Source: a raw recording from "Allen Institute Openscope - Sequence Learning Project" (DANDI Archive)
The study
Head-fixed mice passively watch three 2 s greyscale natural movie clips (A, B, C) while a multi-plane two-photon microscope images four visual cortical areas at two depths each. Random-order sessions come before and after training with the fixed sequence A-B-C. The collection was made to ask whether cortical neurons come to predict a learned sequence, and whether this is common to several areas.

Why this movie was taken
It is an excerpt, not chosen for its content, 50 min into a random-order session with three earlier training sessions on record. Awake male mouse 684475, 109 days old, Cux2-CreERT2;Camk2a-tTA;Ai93(TITL-GCaMP6f); posteromedial visual cortex (PM), 170 µm deep. GCaMP6f in upper-layer excitatory neurons brightens when a cell fires. Left: fluorescence, fixed contrast. Right: same field as dF/F against each pixel's median in this clip, 0% black to +50% white; flickering speckle is noise. 142 frames, 0-59.26 s, about 0.42 s apart, each averaging 4 raw frames; motion-corrected, smoothed; 1.21 µm per pixel. Onsets (s): B -1.2; C 8.8, 22.8, 30.8, 38.8, 44.8, 52.8, 58.8; B 12.8, 16.8, 20.8, 24.8; A 26.8, 36.8, 56.8; grey screen in all other 2 s slots from 0.8. Running speed is recorded as 0 throughout.

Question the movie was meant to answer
Which cells, if any, change in fluorescence, when, and is there any relation to the clips or grey screen?

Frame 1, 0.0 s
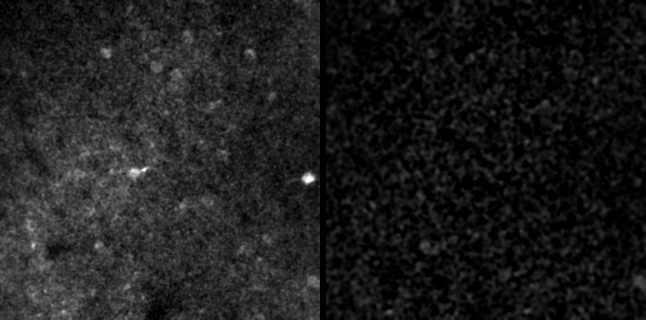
Layer 2/3 excitatory neurons in this patch of PM, a higher visual area, sit in a mesh of their own and their neighbours' dendrites and axons. When such a cell spikes, calcium enters through voltage-gated channels and binds GCaMP6f, which brightens within tens to hundreds of milliseconds and fades over roughly a second as calcium is cleared. Firing should therefore appear as a soma-sized flash lasting a few frames. The mouse is awake and still, and clips arrive in random order separated by irregular grey periods, so the test is whether any cell follows a particular clip, an onset or offset, or nothing on the screen.

Clip B is in its second half, yet the population is mostly quiet. Scattered somata and diffuse neuropil glow dimly, and dark gaps are probably blood vessels. The brightest compact cell-like body and the short bright process-like structure barely register in dF/F, so their brightness is close to their usual level; high indicator content, chronically raised calcium or autofluorescence could explain it. One soma near a dark gap, and perhaps another at the field's edge, stand faintly above their medians. These could be weak or decaying responses, but one frame cannot separate them from noise or link them to B.

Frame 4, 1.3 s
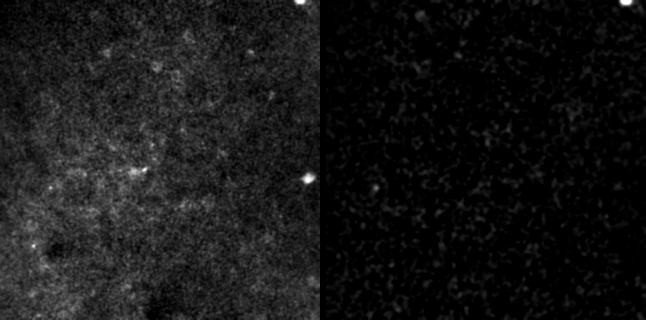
One neuron at the field's edge becomes strongly active. Its body brightens by 0.4 s, is much brighter at 0.8 s with a faint process leading away, and still saturates dF/F at 1.3 s. A burst probably loaded it with calcium faster than it could be cleared. The nearby landmarks hold their positions, so a sideways shift bringing it into view is unlikely. It began about 1.6 s into clip B, before the grey screen, so it cannot be an offset response; a link to B needs repeats.

At 0.4 s a cluster of compact spots, several elongated, also lights up together, then nearly vanishes by 0.8 s. They look smaller than somata and are probably pieces of dendrite or axon crossing the plane, perhaps of one cell, where calcium clears quickly. A brief focus shift could mimic this.

The faint somata noted earlier have returned toward baseline, which fits small decaying responses or noise. Most of the population stays quiet as grey begins.

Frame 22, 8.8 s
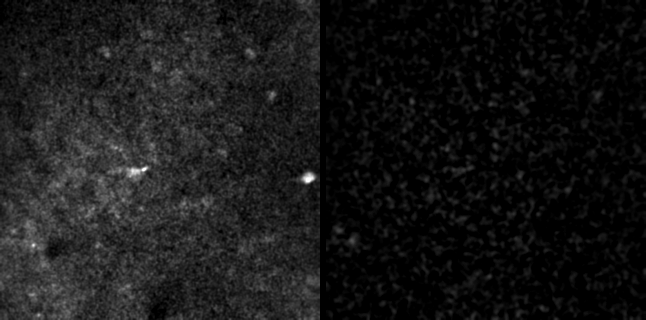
The edge neuron clears its calcium: its soma still clips at 1.3 s, is weaker at 1.7 s and is gone by 2.1 s, and it stays quiet through the grey screen. That suits a brief burst followed by extrusion and buffering, with no sign of sustained firing. Because dF/F saturates at +50%, the burst's size is unknown.

Other activity is sparse and unsynchronised. One soma-sized body, probably a neuron, rises weakly at 3.8 s, settles, then fires more strongly at 5.5 s and fades by 6.3 s, while a different body flashes at 4.2 s. At 5.9 s a small, persistent bright point beside the probable vessel saturates; it is still bright at 6.3 s, when a weaker distant spot appears, and is near baseline by 7.1 s. The vessel-side point looks smaller than a soma and is probably a dendrite or axon crossing the plane. These events fall 3-5.5 s after B ended, with grey throughout, so they probably reflect ongoing, internally driven activity.

Clip C starts now; near-baseline signals are expected before any response can develop.

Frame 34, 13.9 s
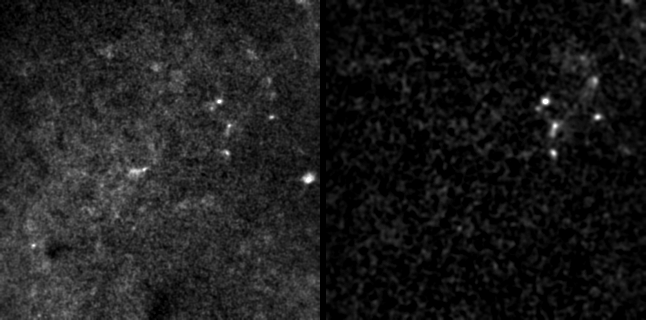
Clip C recruits several neurons together midway and one more near its end, and then a set of fine processes repeats its response to clip B. At 9.7 s, 0.9 s into C, one neuron brightens as a ring, as expected when GCaMP6f fills the cytoplasm but not the nucleus. At 10.1 s it is stronger, and at least three other bodies are lit with it: one beside the lower dark gap, one further up the field and an elongated one near the upper edge. All fade by 10.5 s except the gap-side body, which lingers weakly and rises again at 13.0 s. By 10.5 s, 1.7 s into C, a different upper-field soma saturates dF/F; it stays bright at 11.3 s and is nearly cleared by 12.2 s, consistent with a burst. One presentation cannot show that C drove any of these.

At 13.9 s, 1.1 s into B, about five compact, partly elongated spots flare amid faint haze, probably dendrites or axons of one cell. They lie in the same places as the cluster at 0.4 s, so the same structure has now been active in the second half of two Bs and in nothing between.

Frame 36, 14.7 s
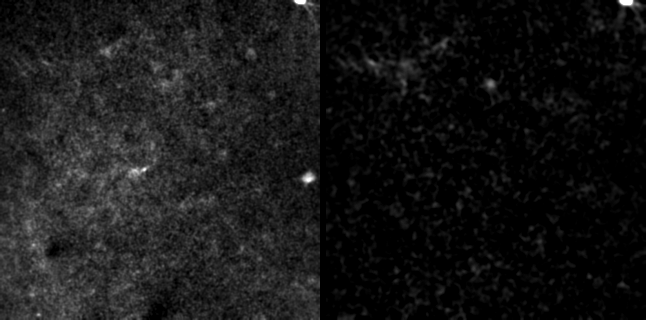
The edge neuron fires strongly late in clip B for a second time. Its soma is only faintly raised at 13.9 s, 1.1 s into the clip, brighter at 14.3 s, and saturates dF/F at 14.7 s with thin processes radiating from it, as expected if a burst loads both soma and proximal dendrites. It lies where the cell of the first B lay, and that cell also rose about 1.6 s into the clip. Two late-B responses with quiet through grey and C between them suggest tuning to something late in B, though two presentations do not exclude coincidence.

The process cluster fades as a group, weaker by 14.3 s and gone by 14.7 s. This shared decay supports pieces of one cell clearing calcium together. It leads the edge neuron in both Bs, so the clip seems to engage different structures at different phases.

Elsewhere, another small soma-like body and a patch of branching processes brighten weakly at 14.7 s. The tissue keeps its position and overall sharpness in this frame, so a focus shift is an unlikely cause.

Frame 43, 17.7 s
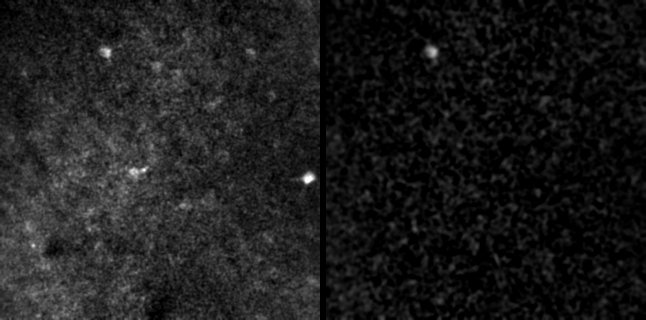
A different neuron fires early in the new clip B. Its soma is near baseline at 16.8 s as B begins, close to saturating dF/F at 17.2 s and already fading at 17.7 s, which fits a short burst followed by calcium clearance. B's opening might have driven it, but no matching early flash was noted in the previous B, so spontaneous firing is as likely.

Before that, the edge neuron cleared its calcium: still saturated at 15.1 s, faint by 15.6 s and gone by 16.0 s, so its brightness in early grey is probably carry-over from late B. The weak branching patch faded faster, by about 15.1 s.

The chronically bright compact cell rises modestly at 16.8 s and settles by 17.2 s, too early to be a response to B. Other landmarks hold steady, so this weakens autofluorescence as its only explanation. The edge neuron is quiet so far, as its late-B timing would predict.

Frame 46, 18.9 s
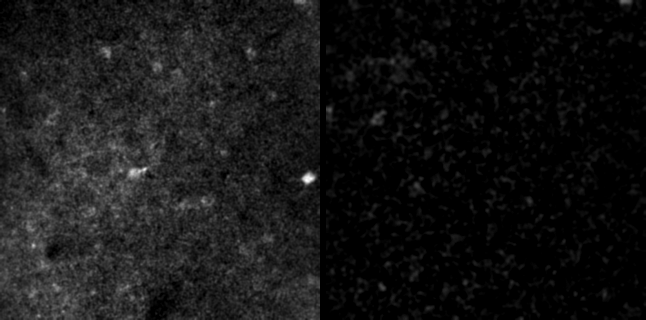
Clip B again engages the same fine processes, then the same edge neuron, both more weakly than before. At 18.1 s, 1.3 s into B, the group of compact, partly elongated spots flares together and is largely gone by 18.5 s, consistent with fine dendrites or axons of one cell clearing calcium quickly. It sits where the clusters of the two earlier Bs sat, 1.6 and 1.1 s into the clip, so three Bs out of three have now activated it and nothing else has. That makes a response to B likely.

The branching processes and the small soma-like body of the previous late B brighten again at 18.5 s, 1.7 s into the clip, and are fading by 18.9 s. A further small body, not seen then, lingers into 18.9 s.

The edge neuron is modestly raised at 18.5 s and remains so as grey begins. Neither value approaches saturation, so its late-B response keeps its timing but varies in size. The early-B soma has returned near baseline, fitting a brief burst.

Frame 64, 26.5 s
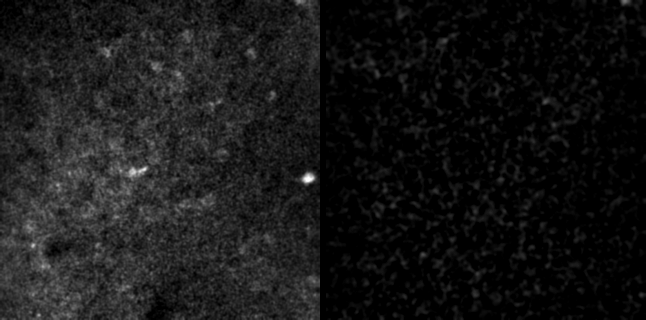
The clips now show repeatable responses in several cells. In B, the process cluster flares 1.1 s into one presentation (21.9 s) and 1.3 s into the next (26.1 s), in the same places as before: five Bs out of five, and never in grey or C. The edge neuron follows each time, bright at 22.7 s, 1.9 s into B, and faintly raised at 26.5 s, 1.7 s into the next. The branching patch also reappears at 22.7 s. B therefore drives a short sequence, processes first and edge neuron later, with variable gain.

C shows the same kind of repeat. The upper-field soma that saturated 1.7 s into the first C is dark until 24.4 s, then saturates at 24.8 s, as this C ends, and fades through the opening of B. Its brightness at 25.2 s is calcium left from C, so it is not an early-B response. The elongated body near the upper edge, active 1.3 s into the first C, is raised again at 24.0-24.4 s, and a nearby edge soma saturates 1.2 s into C.

The early-B soma of 17.2 s stays silent in both of these Bs, so that event did not repeat. A compact spot with a faint process, at 22.3-22.7 s, and one soma mid-grey at 20.2 s also brighten.

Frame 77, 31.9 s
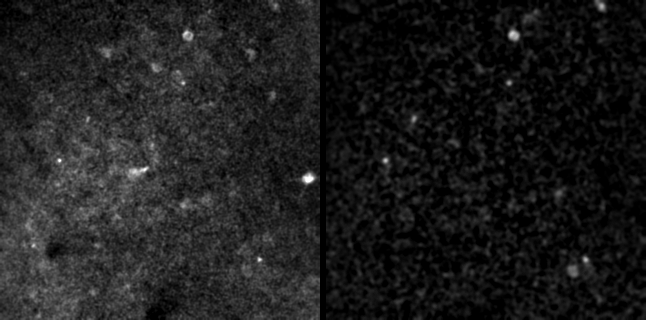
The edge neuron completes its fifth late-B response, and clip A then recruits neurons of its own. The edge soma, faint 1.7 s into B, saturates at 26.9 s, at the switch, and decays through 27.3 s. The rise began before A, as in the earlier Bs, so late-B drive explains it better than the change of clip.

In A, an upper-field soma rises weakly at 26.9-27.3 s, a second soma saturates at 27.7 s, 0.9 s in, and a third near the dark gap glows at 28.2 s. The vessel-side point flares too, at 27.7 s, although its earlier flare came in grey. A corner soma fires at 29.0-29.4 s in grey; 30.3 s is quiet.

At 31.1 s, 0.3 s into C, the compact spot of 22.3 s saturates together with a beaded process, probably one calcium-loaded dendrite or small soma with its process; since it first fired in B, it follows neither clip. An edge soma on the far side rises with it. At 31.5 s the ring-like neuron of the first C saturates again, 0.7 s into the clip. By 31.9 s the late-C soma is rising as a ring, and the upper edge soma that fired 1.2 s into the previous C is raised at the same phase.

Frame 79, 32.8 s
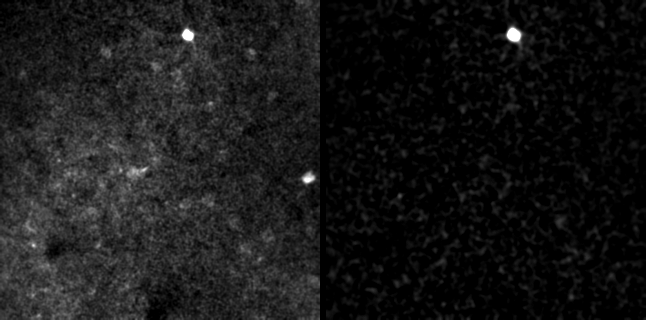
The late-C neuron fires progressively harder through the second half of clip C. Its soma is a moderately raised ring at 31.9 s, 1.1 s into C, clips dF/F in its centre at 32.4 s, and saturates over a larger area at 32.8 s with a faint process leading away. That stepwise climb fits repeated spikes adding calcium faster than it is cleared. The ring disappears at the peak probably because the signal clips. The rise precedes the grey screen, so it cannot be an offset response. By position it is the soma that saturated 1.7 s into the first C and as the second C ended, so all three complete Cs have driven it late in the clip. Late-C tuning is now likely, with an onset that varies by up to about a second.

The scattered points, the edge soma and a dim lower soma all return close to baseline by 32.4 s. Fast clearance is possible, but the tissue was slightly sharper at 31.9 s, so some of the faint points may reflect focus. That would not explain the ring neuron's sustained climb.

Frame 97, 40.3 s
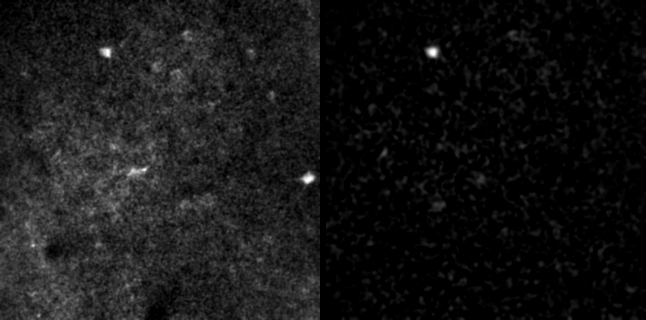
Grey, A and C each bring firing in different neurons, and the A response is a repeat. The late-C neuron has cleared its calcium by 34.0 s. In grey, the compact body and its process saturate again at 33.6-34.0 s, and the vessel-side point flares at 35.3 s. At 35.7 s the chronically bright edge cell saturates with several dendrites radiating from it, about 1.1 s before A, and stays raised until 37.4 s. A burst that fills dendrites shows it is a living neuron and rules out autofluorescence as the only cause of its brightness.

In A, the soma that saturated 0.9 s into the first A saturates 0.6 s in, at 37.4 s, and the gap-side soma follows, saturating at 38.2 s. The upper-field soma of early A is also faintly raised at 37.0 s. The same three cells have thus followed both As in the same order.

In C, the far-edge soma is bright 0.3 s after onset and cleared by 40.3 s. An upper-field soma, by position the one that fired early in B at 17.2 s, is rising at 39.1 s, saturates with its dendrites at 39.5 s, 0.7 s into C, and is already decaying at 40.3 s. The late-C neuron is not yet clearly active, but in the second C it was dark until the clip ended.

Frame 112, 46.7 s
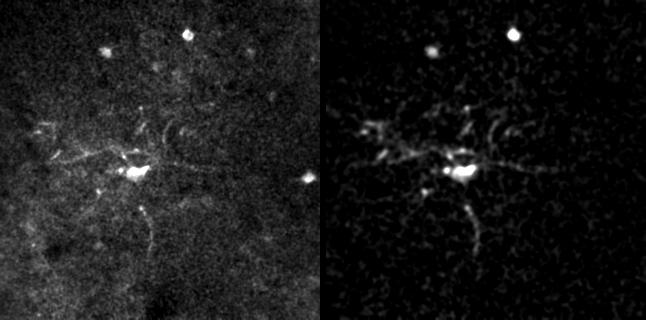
Two upper-field neurons fire in the same order in successive Cs, now strong evidence for a relation to C. The early one, decaying since its peak 0.7 s into the previous C, is nearly cleared at 41.2 s; it saturates with radiating dendrites 0.6 s into the new C and is decaying at 46.7 s. The late one saturates at 40.8 s, just as the previous C ends, and again 1.9 s into this one, so every complete C so far has driven it near its end. The far-edge soma is bright 0.2-0.6 s into this C, as in the last two, with a smaller event at 41.2 s in grey.

Grey also holds a dendritic event. At 41.6 s a set of branching processes lights up without any soma, faintly begun at 40.8 s and fading by 42.0 s.

At 46.7 s the chronically bright short structure saturates together with a wide arbour, so it is probably the soma or a proximal dendrite of a single neuron whose branches fill by backpropagating spikes or dendritic calcium entry. Much of the 41.6 s pattern lies on this arbour. Its dendrites may therefore have been active earlier without the body, though an overlapping second cell is possible. Neither late-B set of processes matches it.

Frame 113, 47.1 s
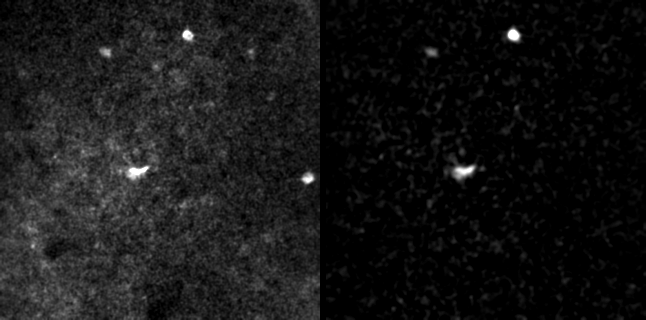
The branching neuron clears calcium from its fine processes much faster than from its central body. The whole arbour lit at 46.7 s, along with the small spot beside the body, has sunk into the noise by 47.1 s, while the body stays strongly raised but smaller and weaker at its margins. Thin dendrites have more membrane per volume, so pumps and exchangers empty them sooner; their weaker signals also reach the noise first. The slow-clearing body is therefore probably a soma or thick proximal dendrite. A focus shift is less likely, since the bright upper-field and edge cells stay sharp. No new burst is evident.

The first upper-field neuron keeps decaying, but its neighbour still saturates dF/F 0.3 s into grey, much as it did 0.4 s after the previous C. That strengthens its late-C repeat. Its rise came before the grey, so this is carry-over or continued spiking, not a pure offset response; clipping hides which.

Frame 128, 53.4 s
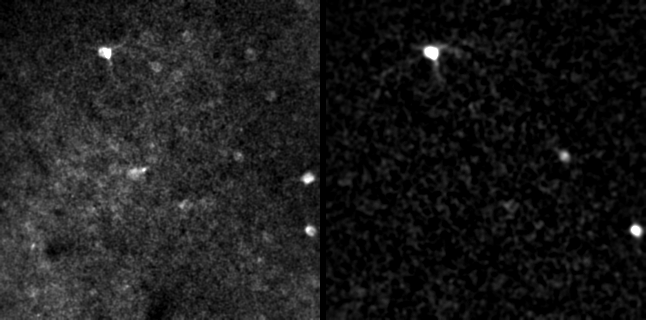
Clip C has again recruited the first upper-field neuron: 0.6 s after onset its soma saturates dF/F and fills its proximal dendrites. It matches by position the cell still decaying at 47.1 s, and it fired equally strongly 0.6-0.7 s into the previous two Cs. It was at baseline through grey from 47.9 to 52.5 s, so a fixed early latency in three successive Cs makes drive by C likely. It was nearly silent in the first three Cs, so the response has grown within this minute. The far-edge soma is active by 0.2 s and saturates alongside it, as it did early in the previous two Cs, and a mid-field soma rises modestly. Nothing shows the sequence is predicted.

The late-C neighbour cleared within 0.8 s, so any firing into grey was brief, and it is not yet active in this C. The branching neuron's body faded to a faint remnant by 47.9 s.

Grey was not silent: the vessel-side point flared, strongest at 48.8 s, with weaker spots near it, a corner soma followed (50.4 s), then the compact body with its trailing process (52.1 s). These structures have fired in grey before, so this activity is probably spontaneous.

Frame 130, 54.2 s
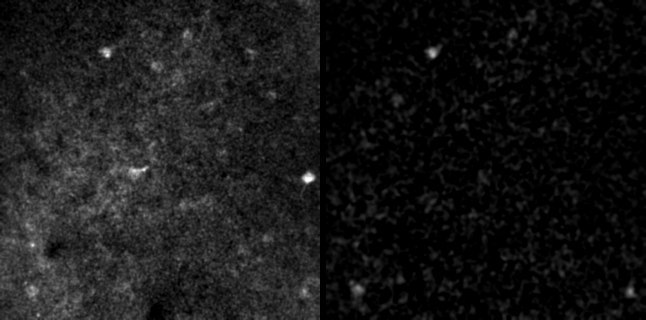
The early-C neuron has stopped its main burst and is clearing calcium while clip C is still on. Its dendrites fade into the noise by 53.8 s while its soma still saturates dF/F, and by 54.2 s, 1.4 s into C, the soma is only moderately raised. Thin branches emptying before the cell body fits this order. The decline argues against sustained firing through C. The two previous Cs followed the same course, peaking 0.6-0.7 s in and decaying before the clip ended, so the cell probably responds to something in C's first second.

The lower edge soma dims to a faint trace by 53.8 s, and the mid-field soma is already at baseline, probably after briefer or weaker firing. The upper edge soma is weakly raised at 53.8 s, 1.0 s into C, close to its phase in earlier Cs, although its response is now small. Two other bodies near the lower corners rise modestly at 54.2 s; one of them also rose 1.6 s into the second and third Cs. The late-C neighbour shows no clear response yet, but its previous late-C peak came at 1.9 s.

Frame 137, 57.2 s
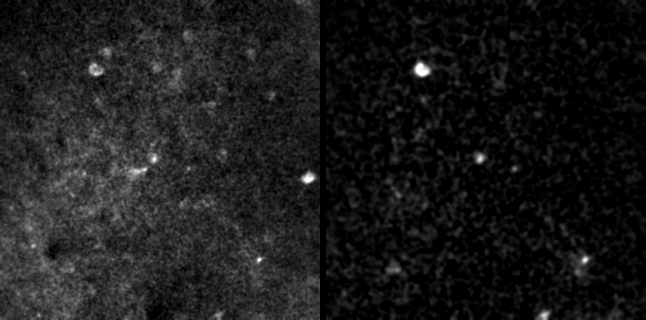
The late-C neuron fires on schedule as the early one finishes clearing. It is at most faint at 54.2 s, saturates dF/F by 54.6 s, 1.8 s into C, stays bright 0.7 s into grey and is only faintly raised at 56.3 s. By position it is the same cell each time, so all six complete Cs in the movie have driven it near their end. Its rise precedes grey, so what follows is calcium clearance or further spiking, not an offset response.

Grey contains its own burst: the compact body saturates along its trailing process from 55.9 s. It is the body seen at 34.0 and 52.1 s in grey, but also in late B (22.3 s) and early C (31.1 s). With no shared clip or phase, spontaneous firing is likely.

At 57.2 s, 0.4 s into A, a nucleus-sparing soma below the early-C neuron saturates. The same cell rose weakly 0.1-0.5 s into both earlier As and was otherwise quiet, so early A probably drives it. A body at the lower edge brightens with it, as in both other As. The small body beside the branching neuron is raised too; it has been active at the start of each A and often just after a clip gave way to grey.

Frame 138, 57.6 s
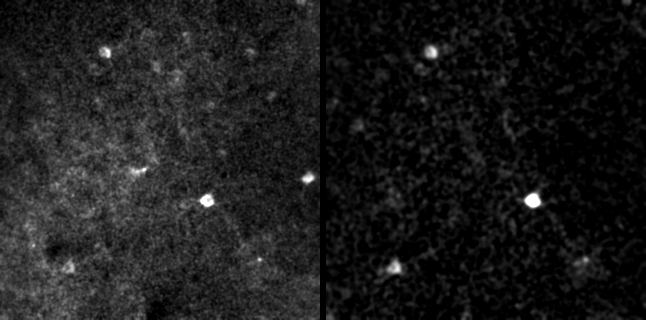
The A-related neurons fire for a third time. A nucleus-sparing soma to the right of and below the branching neuron goes from near baseline to saturating dF/F by 57.6 s, 0.8 s into A, with a faint process leading away, as a burst would produce. It lies where the cell that saturated 0.6-0.9 s into both earlier As lay, and it has not fired clearly outside A. The soma near the dark gap brightens moderately with it, as it followed it in both earlier As. Three repeats in three presentations, with quiet in B, C and grey, make a response to A likely.

The early-A neuron falls from saturation to a faint ring in one frame, suggesting a brief burst and fast clearance. The body just above it, the early-C neuron, rises modestly during A, so its firing is not exclusive to C.

The small body beside the branching neuron and the lower edge body fade. Slight focus shift may contribute to weak changes, but the short bright structure and right-edge cell stay in place, so it hardly explains the new burst.

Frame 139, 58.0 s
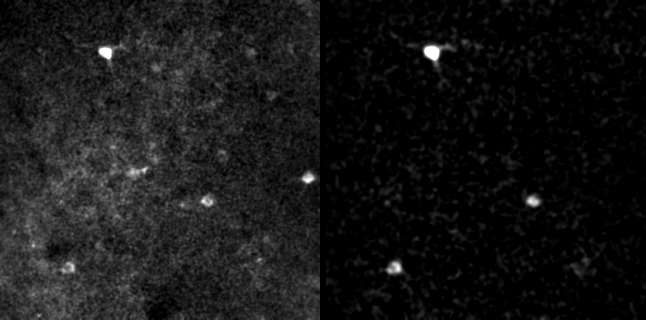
The early-C neuron now fires a strong burst during clip A. Its soma, only moderately raised at 57.6 s, saturates dF/F at 58.0 s, 1.2 s into A, as calcium fills several proximal dendrites, much as it did in the last three Cs. The next C starts 0.8 s later, so this burst cannot be a response to it. The cell was silent in the two earlier As, so A does not drive it reliably. Together with its single early-B event, this suggests spontaneous or state-dependent firing on top of its C response, although a weak input from A is possible. With order randomised, anticipation of C is not supported either.

The A neuron below and to the right of the branching cell has dropped from saturation to a moderate, nucleus-sparing ring, so its burst was brief and calcium is clearing. Its faint process has already gone dark, again ahead of the soma. The soma near the dark gap stays moderately raised, suggesting slower clearance or continued spiking, while the early-A neuron has returned to baseline.

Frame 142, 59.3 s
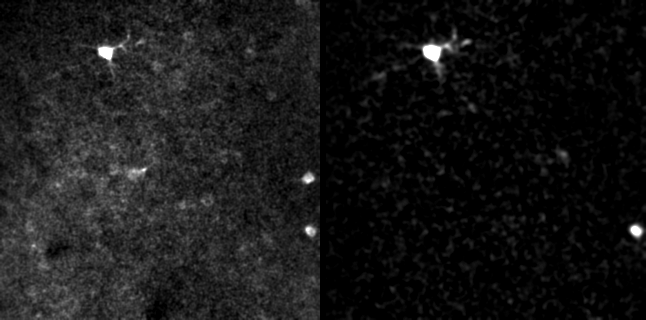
The early-C neuron fires a second burst just after clip C begins, so its A activity and C response are separate events. After the A burst its dendrites are dark by 58.4 s and its soma shrinks through 58.8 s as calcium clears; by 59.3 s, 0.5 s into C, the soma and radiating dendrites refill. This is the fourth successive C with strong firing 0.5-0.7 s after onset, following three Cs in which it barely responded. C now drives it consistently, though not exclusively.

The lower edge soma, at baseline at 58.4 s, rises slightly at 58.8 s and saturates by 59.3 s. By position it is the cell that fired in the first 0.6 s of each of the four Cs before this one, and it too was silent in the first two. Its first rise coincides with onset, but frame averaging blurs whether it preceded C, so it is no evidence of prediction.

The two A-active somata clear, the one near the dark gap more slowly. Overall, most neurons stay quiet, but a small set follows each clip at a characteristic phase, among bursts with no relation to the screen.

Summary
Layer 2/3 excitatory neurons in PM spike sparsely. Each burst admits calcium that brightens GCaMP6f in the soma and sometimes its dendrites, then clears within about 1-2 s, usually earlier from thin branches. Most of the field is dark at any moment and never fires together at a clip switch.

Within this quiet, small sets of cells return at the same phase of the same clip. In B, a cluster of fine processes flares 1.1-1.6 s in (0.4, 13.9, 18.1, 21.9, 26.1 s) and an edge neuron follows as the clip ends (0.8, 14.7, 18.9, 22.7, 26.9 s). In A, an early soma, a second soma 0.6-0.9 s in (27.7, 37.4, 57.6 s) and one beside the dark gap fire in turn. In C, one upper neuron fires as the clip ends (10.5, 24.8, 32.8, 40.8, 46.7, 54.6 s). From 39.5 s another joins 0.5-0.7 s in.

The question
Yes: cells change, and several are related to the clips. The process cluster and the edge neuron responded in five of five Bs, three somata in three of three As, and the late-C neuron in all six complete Cs. The process cluster and the main A soma showed no clear event elsewhere. Shuffling the clip labels among the 2 s slots removes nearly all of this repetition. Weaker cells also repeat about 1-1.6 s into C. Two early-C cells were less consistent: the upper one fired strongly in the last four of seven Cs, once in B (17.2 s) and once in A (58.0 s); the lower edge soma fired in the last five.

Other activity has no such relation. The vessel-side point, corner soma and compact body with its process fired at scattered times, mostly in grey, and the chronically bright cell burst in grey at 35.7 s. No cell clearly responds to grey itself, though one small body often brightened just after a clip gave way to grey and at A's start. Few repeats, clipped dF/F and 0.42 s frames limit finer claims. Nothing tests sequence prediction, since the order was random.

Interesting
1. Each clip seems to be tiled in time: processes then edge neuron in B, three somata in A, early and late cells in C. In other work nearly all AM-PM neurons fire in particular segments of a movie (PMC10619982), so the cells may follow different features; local circuitry passing activity along is the alternative. Confident of the order, unsure of the cause. Shifted, cropped or reversed clips would separate these.

2. The early-C neuron and the lower edge soma were silent in the first two Cs and strong in the last four, while the late-C neuron kept firing. Arousal, gaze or input-specific adaptation could change some cells' gain. In V1, responses to natural clips keep their timing but vary in gain over weeks (PMC8397750); here it happens within a minute. Moderately sure of the change. Pupil and eye-position records from the session would test it.

3. At 41.6 s branching processes lit up without a soma, largely along the arbour that filled with its cell body at 46.7 s. This may be a dendritic event that did not drive the soma, or a second cell with overlapping branches. Low confidence. Fast volumetric imaging of a sparsely labelled cell would decide. The bright cell's burst at 35.7 s filled its dendrites, so it is a living neuron; aberrant cortex-wide events are known in some Ai93 crosses, rarely with Cux2 (PMC5604087), and no population-wide event appears here.

